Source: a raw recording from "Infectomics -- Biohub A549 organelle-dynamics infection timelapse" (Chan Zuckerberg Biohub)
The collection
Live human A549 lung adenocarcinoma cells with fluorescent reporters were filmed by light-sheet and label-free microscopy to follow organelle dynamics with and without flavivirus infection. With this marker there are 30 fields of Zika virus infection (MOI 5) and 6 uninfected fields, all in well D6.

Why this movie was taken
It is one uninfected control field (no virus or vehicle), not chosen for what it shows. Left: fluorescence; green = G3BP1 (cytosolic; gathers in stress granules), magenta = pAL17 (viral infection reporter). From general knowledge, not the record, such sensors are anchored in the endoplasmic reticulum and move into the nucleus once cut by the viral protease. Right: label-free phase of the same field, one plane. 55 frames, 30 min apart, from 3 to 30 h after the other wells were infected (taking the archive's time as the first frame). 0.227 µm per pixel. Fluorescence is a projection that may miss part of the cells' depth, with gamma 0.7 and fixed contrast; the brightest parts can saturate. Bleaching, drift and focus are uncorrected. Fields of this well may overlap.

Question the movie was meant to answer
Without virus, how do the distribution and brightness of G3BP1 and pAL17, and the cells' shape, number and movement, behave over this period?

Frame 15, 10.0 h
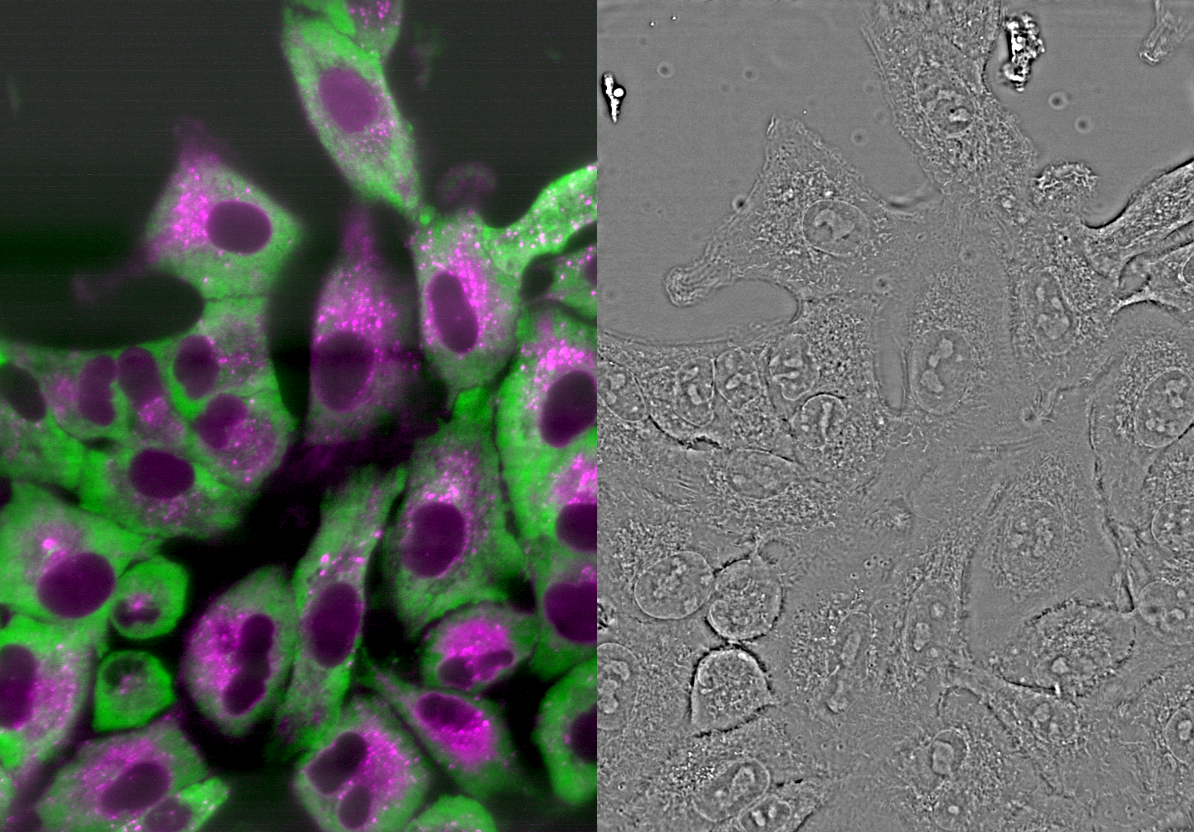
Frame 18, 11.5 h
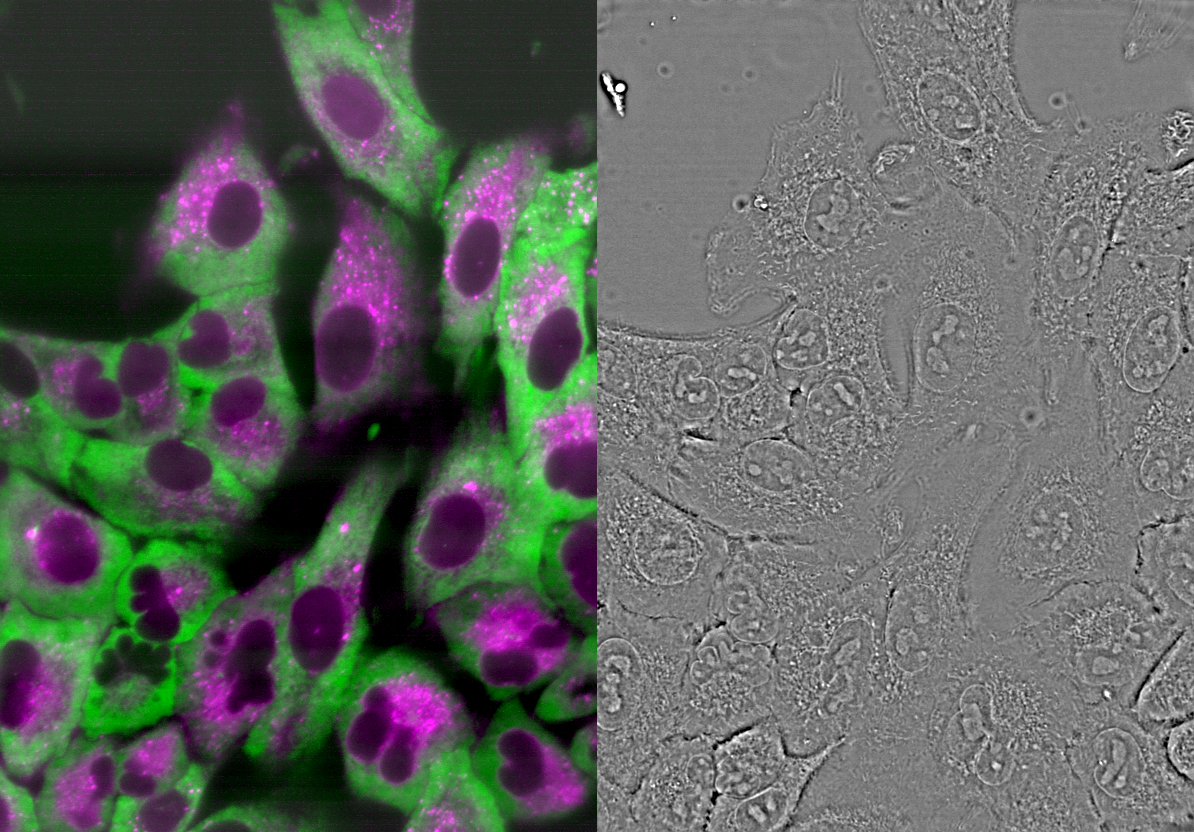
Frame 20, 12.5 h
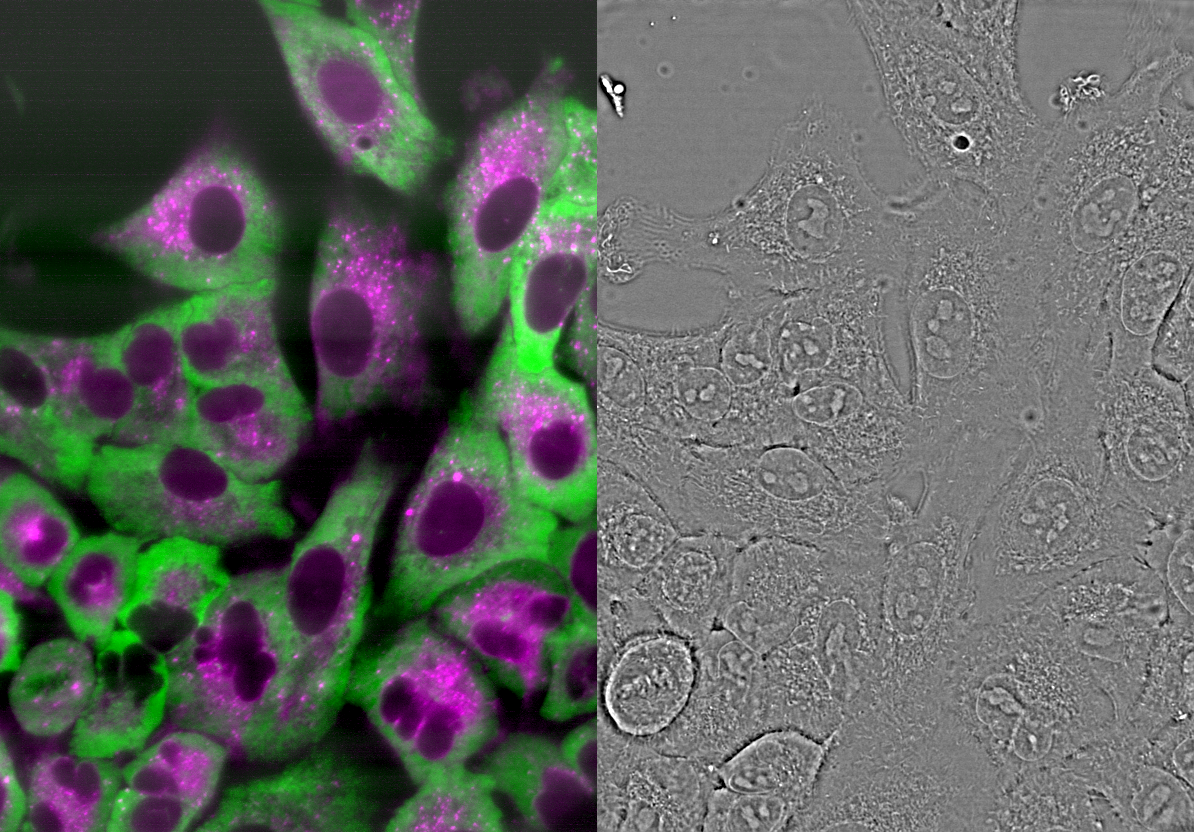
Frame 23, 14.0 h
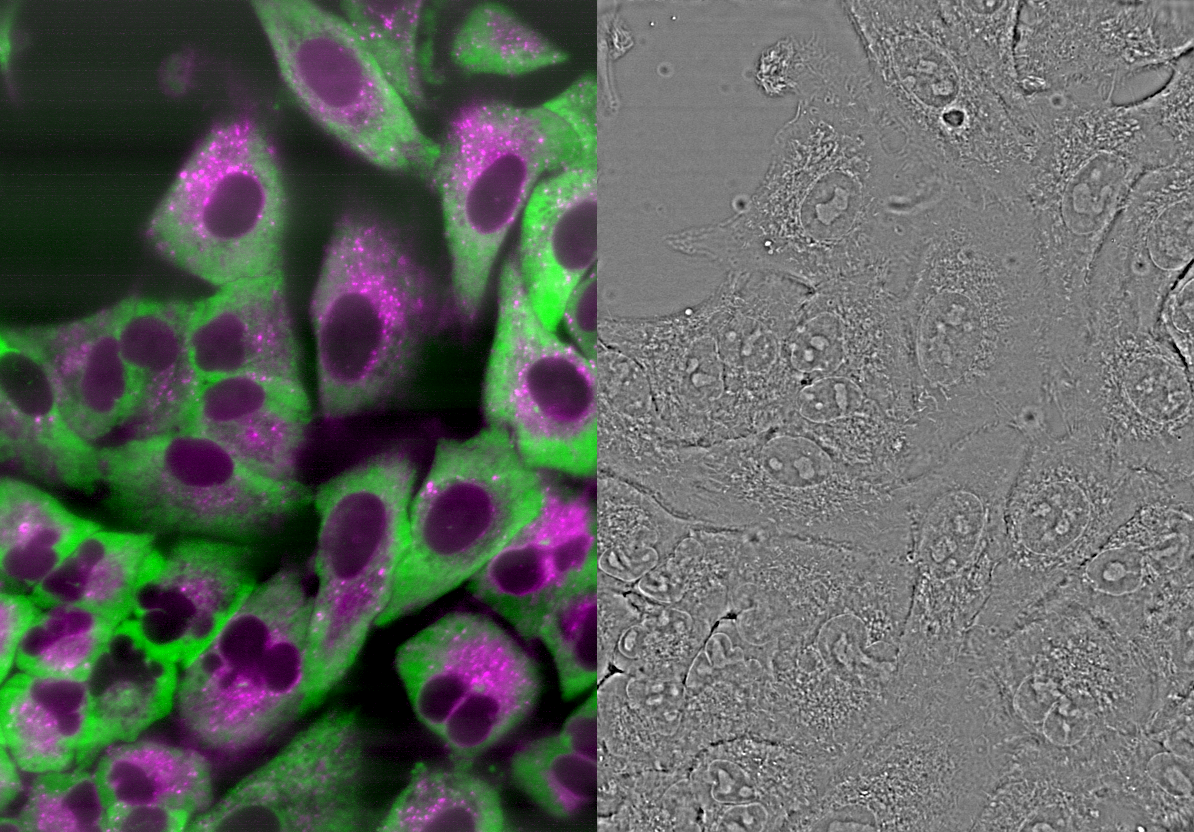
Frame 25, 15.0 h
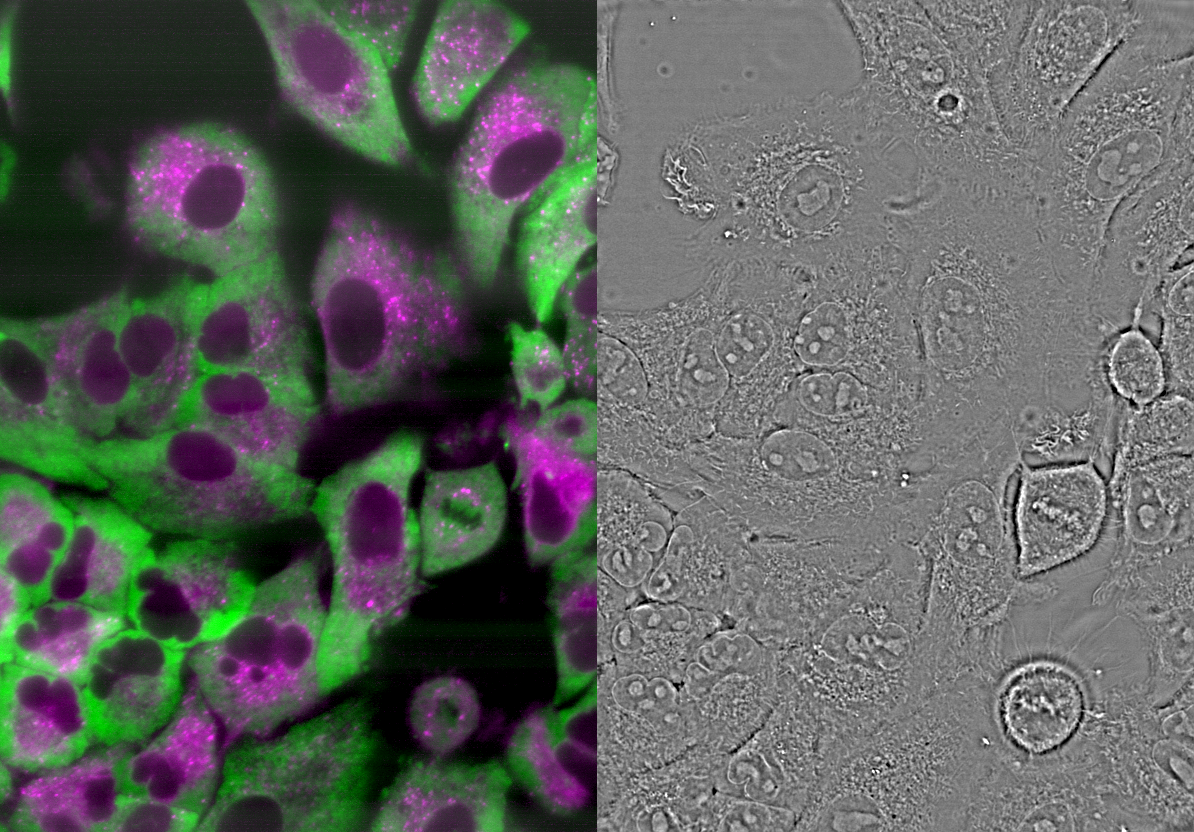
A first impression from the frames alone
Nuclear fragmentation recurs in two successive mitoses of what appears to be one lineage. The G3BP1-rich cell divides at 9.5-10 h and both daughters form petal-like nuclei that never become single smooth ovals. The lower one loses its lobes by 28.0 h, gives rounded daughters by 28.5 h, and by 29-30 h shows a cluster of several separate G3BP1-excluding bodies. If the lineage is continuous, a multilobed cell completed a cycle in about 18 h and fragmented again, apparently more severely, while its sister stayed lobed and undivided. Missegregation with micronucleation is an established route. A heritable reassembly or lamina defect, or a damaging effect of the reporters or light, is my inference. One binucleate cell after furrow regression is also possible at the end.

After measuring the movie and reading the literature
Lobed nuclei follow many divisions, not one family
In uninfected lung cancer cells one family did show lobed nuclei after two divisions in a row, but cells starting with smooth nuclei also produced lobed daughters, so nothing here shows that the lobing is inherited.

Untested first: the cause. Without DNA, lamin or tubulin labels, faster sampling, or unfilmed and parental cells, neither missegregation nor a lamina defect nor light damage can be decided.

The lineage itself is real (1 lineage). Viewed in every frame, the G3BP1-rich cell is in mitosis at 9.5 h and gives two daughters at 10 h. The lower one stays three- to five-lobed, re-enters mitosis at 28.0 h and makes two rounded cells at 28.5 h, again with lobed nuclei. A lobed cell therefore completed a cycle in about 18 h.

Three parts of the first description need correction. The mother was smooth before dividing (solidity 0.96), after being notched at 3-5 h. The upper sister largely recovered, from 0.79-0.91 to 0.92-0.96. And the final 'several separate bodies' are mostly lobes: the label-free plane draws one outline around the main bodies of a granddaughter. The fluorescence projection may miss part of the depth, which could make joined lobes look separate; it did not create the lobing, which phase shows independently. A more severe second round is not supported (0.81 and 0.74, then 0.84 and 0.82).

Neighbours are the useful comparison. In this movie, 9 of 11 usable daughters of smooth mothers, and 6 of 6 daughters of lobed mothers, had lower solidity than any smooth mother measured (7 mothers, 0.94-0.98). The two daughter groups did not differ (p=0.35), but the sample is small, unblinded, selected for visibility and contains sisters, so inheritance is undetected, not disproved. Two uninfected movies also contain lobed mothers with lobed daughters; fields overlap within one well.

Several results go against a simple cyclic story. Of six daughters followed to 26.5 h only three became smooth or nearly so; the lower sister, M10a and M10b did not, and some early masks were contaminated. Another daughter was still lobed 11 h after division. The earliest divisions gave milder shapes, which leaves room for light damage, although lobed nuclei exist at the first frame of every field. And the lineage's own daughters are among the most lobed measured, which a lineage-specific defect would also give.

The best reading, about 70%, is that lobing arises at mitotic exit in many cells here, so two rounds in one lineage need no inherited defect. Wrapping around the spindle pole is inference. The nearest opened paper, PMC6051344, shows micronuclei recurring over divisions; PMC12669695 and PMC4350100 show lobing at exit after perturbation; PMC13672370 finds stable solidity in control RPE-1. What is left is a small description of this culture. Its use is practical: lobed nuclei in the infected wells should not be credited to virus without these controls. The record is silent on this.

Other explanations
1. Missegregation with micronucleation recurring over divisions. About 30% as main cause, likelier as contributor. For: satellite bodies in the magenta-rich neighbour that divides at 16 h and in its daughter; patchy chromatin exclusion at frame 51. Against in this lineage: phase shows joined lobes. Untested: no DNA label, anaphase missed at 30 min.
2. Lineage-specific heritable lamina or reassembly defect. About 10%. For: two rounds; lower daughter lobed all cycle; lineage daughters are among the most lobed measured (0.74, 0.81). Against: smooth mother, recovering sister, other lineages lobed too. Not excluded by the small comparison.
3. Light or reporter damage as contributor. About 25%. For: earliest mitoses mildest; strongly lobed cells often G3BP1-bright (impression, not measured). Against as sole cause: lobed nuclei already at frame 1 in all 4 other fields and in this one. Damage from reporter expression before filming is untested.
4. Furrow regression at the end: about 5%.
5. Projection or crowding: not the source of lobing (phase agrees), but likely inflates the body count.
Percentages overlap because causes may combine.

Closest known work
Nearest opened: PMC6051344 (passages). About 70% of divisions keep a micronucleus over successive divisions. Same: abnormal nuclear form recurs in consecutive mitoses. Differs: labelled micronuclei in RPE-1 p53kd; here mostly joined lobes, smooth first mother, no DNA marker.
PMC12669695 (passages): Aurora A loss bends segregated chromosomes around NuMA-rich poles and lowers nuclear solidity at exit. Same: shape lost at exit. Differs: perturbed HeLa.
PMC4350100 (passages): YB-1 knockdown gives lobulated G1 nuclei through misplaced microtubules; notes that lobulated nuclei occur in some cancer cells. Differs: HeLa knockdown.
PMC13672370 (passages): solidity stays stable from G2 to G1 in control RPE-1 but falls after mitotic slippage. Contrast: here ordinary two-daughter divisions lower it.
PMC13761373, PMC7502055, PMC10620154: abstracts only.
Left as new: only a small description that unperturbed A549 reporter cells with smooth nuclei often give lobed daughters.

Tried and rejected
Whole-field segmentation of G3BP1 holes took gaps for nuclei and merged sisters: not used. First lineage tracker merged both daughters, replaced; the mother's trace there fails at frames 9-13. First mitosis catalogue merged neighbours, redone with competitor seeds; merges remain in M6a, M6b, M2b, and the upper lineage daughter's mask includes a small extra piece. M10's mother is cut by the image edge. Relaxation test gave only 3 of 6 smooth, so my earlier 'usually smooth out' is withdrawn; 3 of its early masks are contaminated. Link of lobing to G3BP1 brightness noticed, not measured. Searches for A549 baseline lobing and G3BP1 effects on nuclear shape found nothing direct.

